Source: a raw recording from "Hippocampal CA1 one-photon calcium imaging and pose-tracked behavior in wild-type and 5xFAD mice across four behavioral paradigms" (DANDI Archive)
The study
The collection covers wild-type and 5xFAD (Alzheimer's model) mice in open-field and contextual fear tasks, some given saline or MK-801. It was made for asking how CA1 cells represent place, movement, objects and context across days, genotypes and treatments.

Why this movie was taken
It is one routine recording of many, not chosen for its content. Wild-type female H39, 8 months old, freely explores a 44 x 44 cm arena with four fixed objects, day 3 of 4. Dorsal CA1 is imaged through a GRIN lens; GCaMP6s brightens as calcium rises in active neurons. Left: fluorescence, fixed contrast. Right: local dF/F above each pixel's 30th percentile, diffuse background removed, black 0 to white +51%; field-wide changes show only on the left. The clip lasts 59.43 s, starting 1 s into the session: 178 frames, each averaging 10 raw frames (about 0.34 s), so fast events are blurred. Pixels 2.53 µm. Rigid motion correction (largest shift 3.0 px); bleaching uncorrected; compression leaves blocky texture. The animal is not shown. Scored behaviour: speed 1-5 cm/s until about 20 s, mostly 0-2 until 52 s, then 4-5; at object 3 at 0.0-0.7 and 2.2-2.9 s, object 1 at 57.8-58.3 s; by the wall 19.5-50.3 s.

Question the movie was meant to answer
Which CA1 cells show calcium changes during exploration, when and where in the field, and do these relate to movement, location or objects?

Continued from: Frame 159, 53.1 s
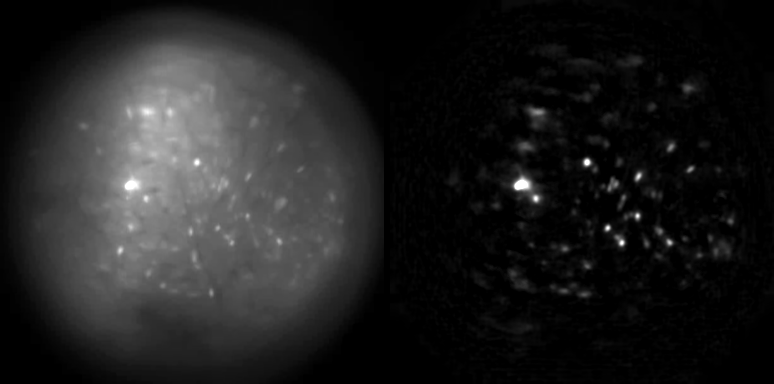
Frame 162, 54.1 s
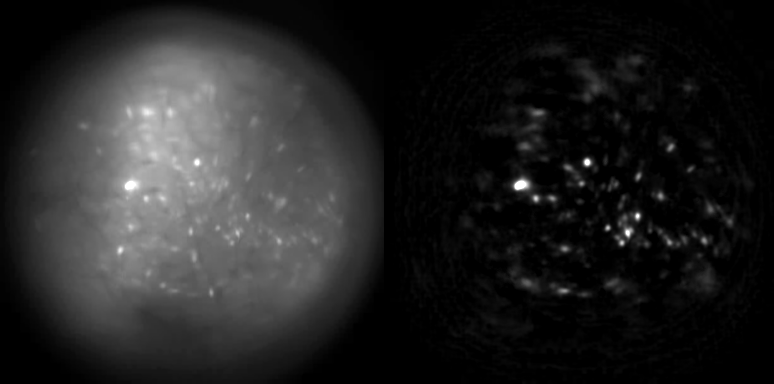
CA1 becomes more active as a whole as the mouse, moving at about 4-5 cm/s, reaches the wall again at 53.3 s: diffuse fluorescence over the field climbs by about 10% within one second, from 53.1 to 54.1 s. This probably sums calcium in many dendrites, axons and out-of-focus cells, although blood-flow or optical changes cannot be excluded.

A new local group is recruited in the dimmer half, close to the border. Among three compact cells already active there, another cell is weak at 53.4 s, strong by 53.7 s and the brightest of the group by 54.1 s, an onset that fits a burst. Two of those neighbours dim as it rises and the third holds, so the group again lacks a common time course. Farther into the dimmer half, a row of soma-sized spots builds progressively, while oblique sources that had appeared by 53.1 s weaken.

In the brighter half, the leading cell stays near maximum, probably through continued spiking, but its shoulder shrinks. That fits a fading close neighbour, though slight tissue movement could also reshape it. Its partner dims as a spot appears beside it. No object contact is scored yet; speed, position and heading are changing together and cannot be separated.

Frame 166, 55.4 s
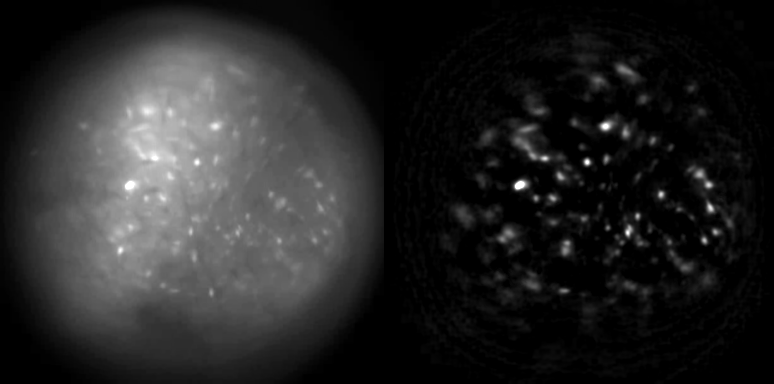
CA1 activity spreads over the field as the mouse keeps moving at 4-5 cm/s along the wall. The diffuse glow keeps climbing and reaches about 17% above its level at 51 s, the highest so far, most likely summed calcium in neuropil and out-of-focus cells. Against it, individual cells are recruited farther apart. In the brighter half, a compact cell barely visible at 54.7 s is clear by 55.1 s and among the strongest by 55.4 s, in the raw fluorescence too, an onset that fits a burst. The elongated source beside it rose earlier, from 54.4 s, so the two probably fire separately. In the dimmer half, one cell peaks around 54.7-55.1 s and then starts to dim, while the group near the border weakens gradually as calcium clears. The leading cell stays bright but narrows further.

Spots near the dimmer half's far edge strengthen from 54.4 s, and a curved band grows across the brighter half, perhaps a process or several merged cells. Broad peripheral patches emerge too. Stable landmarks shift by at most about two microns and widen little, so movement may reshape these patches but does not account for a field-wide rise. Object 1 contact is not scored until 57.8 s; approach, position and speed all remain possible drivers.

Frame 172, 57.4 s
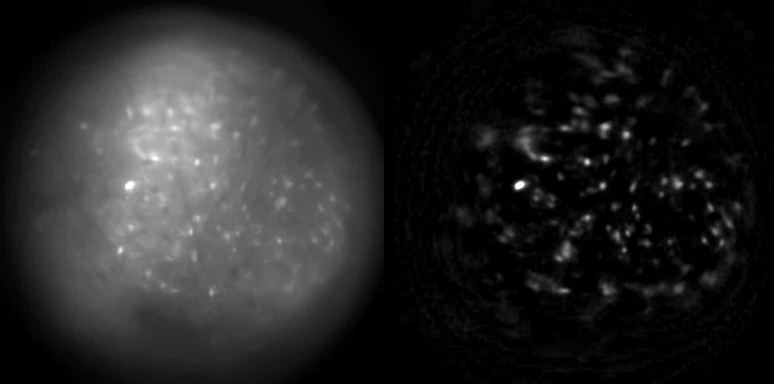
CA1 keeps recruiting cells in sequence as the mouse moves, still before the scored contact with object 1. In the brighter half, one strong cell fades while the neighbour beside it brightens by 55.7 s, overtakes it by 56.1 s and declines by 57.4 s, consistent with successive bursts and slow calcium clearance. Near the centre, the compact cell that had joined the border group at 41 s fires again, emerging by 56.1 s and peaking around 56.4 s before it dims. In the dimmer half, the elongated cell that burst at 23.5 s builds again from 56.1 s to 57.1 s as a nearby cell fades, and a softer spot joins beside it by 57.4 s. Both cells were last strongly active while the mouse sat by the wall, so they are reused in different situations.

The leading cell remains at display maximum and its raw signal does not fall, so it probably keeps spiking. The mouse has covered roughly 24 cm since 52 s, so a single small place field would explain this plateau poorly unless its path curves.

The diffuse glow peaks near 55.7 s and falls by about 6% by 57.4 s, although speed stays near 4 cm/s, so the two are not locked. Soft rows emerge in the brighter half as broad edge patches fade; small tissue movement may contribute. Approach to object 1 remains confounded with position and speed.

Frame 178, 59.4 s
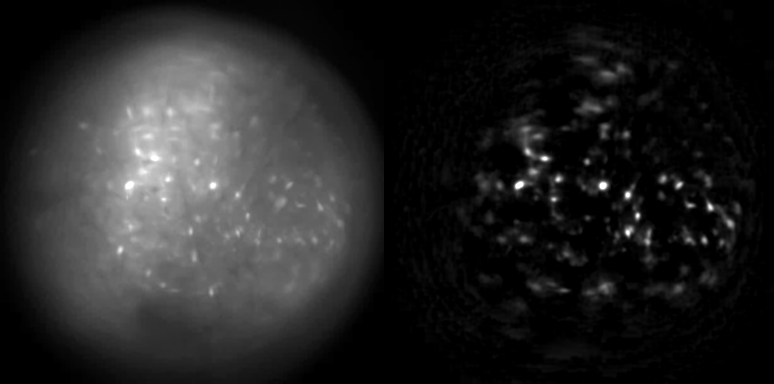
CA1 recruits several cells during and just after the scored contact with object 1, but they do not respond as one group. In the dimmer half, the cell that had been building since 56.1 s jumps to a peak at 58.1-58.4 s, during or right after the contact, then dims. The compact central cell that peaked at 56.4 s starts to strengthen again by 58.1 s, is strong by 58.4 s and stays at maximum from 58.8 s, in the raw fluorescence too, so it probably spikes repeatedly as the mouse leaves the wall and object for the centre zone at 58.3 s.

Beside the long-leading cell, which shrinks slightly, a spot appears by 58.4 s and another by 59.1 s. In the dimmer half near the border, at least three spots brighten in staggered order from 58.8 to 59.4 s, too late for an immediate contact response, and the diffuse glow rises again by about 5%.

Contact may have boosted the first two cells, but it cannot be their only trigger: both were already active before it, and both had fired strongly far earlier, at 23-28 s and 40-44 s, by the wall and away from any object. A single visit at about 4 cm/s cannot separate object from place, heading or speed. Across the clip, turnover continued with and without contact or much travel.

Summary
Dorsal CA1 holds tightly packed pyramidal cells, driven by CA3 and entorhinal inputs and kept mostly quiet by inhibition. Spikes admit calcium, which GCaMP6s reports with a slow decay. Throughout this minute a sparse ensemble was active, and its membership kept changing. Cells typically rose within about a second and took about 3 s to fall to half. The strongest recruitment steps came at 7-8 s, when the area of strong signal doubled, and at 17-18 s, when about seventeen sources started within a second, more than chance would give. Turnover continued while the mouse was nearly still by the wall: a haloed source peaked near 28-31 s, a border group formed at 40-41 s and then split up, and one cell held a plateau from 46 s. A brighter-half pair switched on at 49.5-50 s, just before the wall exit, and one member stayed near maximum to the end. On top of this, the diffuse glow of the whole field rose and fell by up to 17%, most sharply at 53-55 s.

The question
Partly answered. The movie shows clearly which compact cells changed, when and where: both halves of the field and the border between them contributed, with strong examples at 13.4, 29.2, 49.7 and 59.4 s. Movement relates most clearly to the diffuse field-wide fluorescence. It was about 9% up at 15-17 s, lowest during stillness and highest after 54 s; across 2 s bins it correlated with speed (r = 0.69, or 0.81 when fluorescence follows speed by 2 s). It is probably summed neuropil and out-of-focus calcium, but blood flow and optics were not controlled. The link is loose: the glow also rose 8% at 35-41 s with the mouse nearly still. Two other mice gave r = 0.65 and 0.41, and this mouse, almost motionless on another day, showed swings of similar size unrelated to speed. The area covered by active cells did not follow speed (r = -0.07). The brighter-half pair rose before wall exit and before faster movement, so neither started it. The two cells that peaked near object 1 were active before contact and had fired earlier by the wall, so they are weak candidates for object coding. Place tuning cannot be tested without position and repeated passes.

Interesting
1. Close neighbours switch on in local groups but follow separate time courses (border group, 40-44 s; row at 49.7 s). They might share some local drive or disinhibition while receiving different inputs, or this might be chance: in freely moving mice, neighbouring CA1 place and object cells are no more alike than distant ones (PMC12933062). Moderately sure of the timing, unsure of the cause. Test: extract separated traces across whole sessions and compare correlation against distance with shuffled data.

2. Large haloed sources rise and fall over seconds during wall-side stillness (29.2 and 49.7 s). They are probably defocused neurons spiking repeatedly. The sensor is driven by the CAG promoter, which is not neuron-specific and can label presumptive astrocytes (PMC8426581), so interneurons or astrocytes are possible. Low confidence in identity. Test: two-photon imaging at several depths with cell-type markers.

3. A few compact spots stay bright in raw fluorescence throughout the clip with little dF/F, including one near the lower edge. They could be steadily active cells, cells with high resting sensor fluorescence, or autofluorescent lipofuscin. The best isolated ones keep their width within about 5% and drift by no more than about 2 µm, so large focus shifts are unlikely to explain the turnover, though small or deep ones remain possible. Confident they persist, unsure why. Test: calcium-insensitive excitation, spectral imaging and histology.

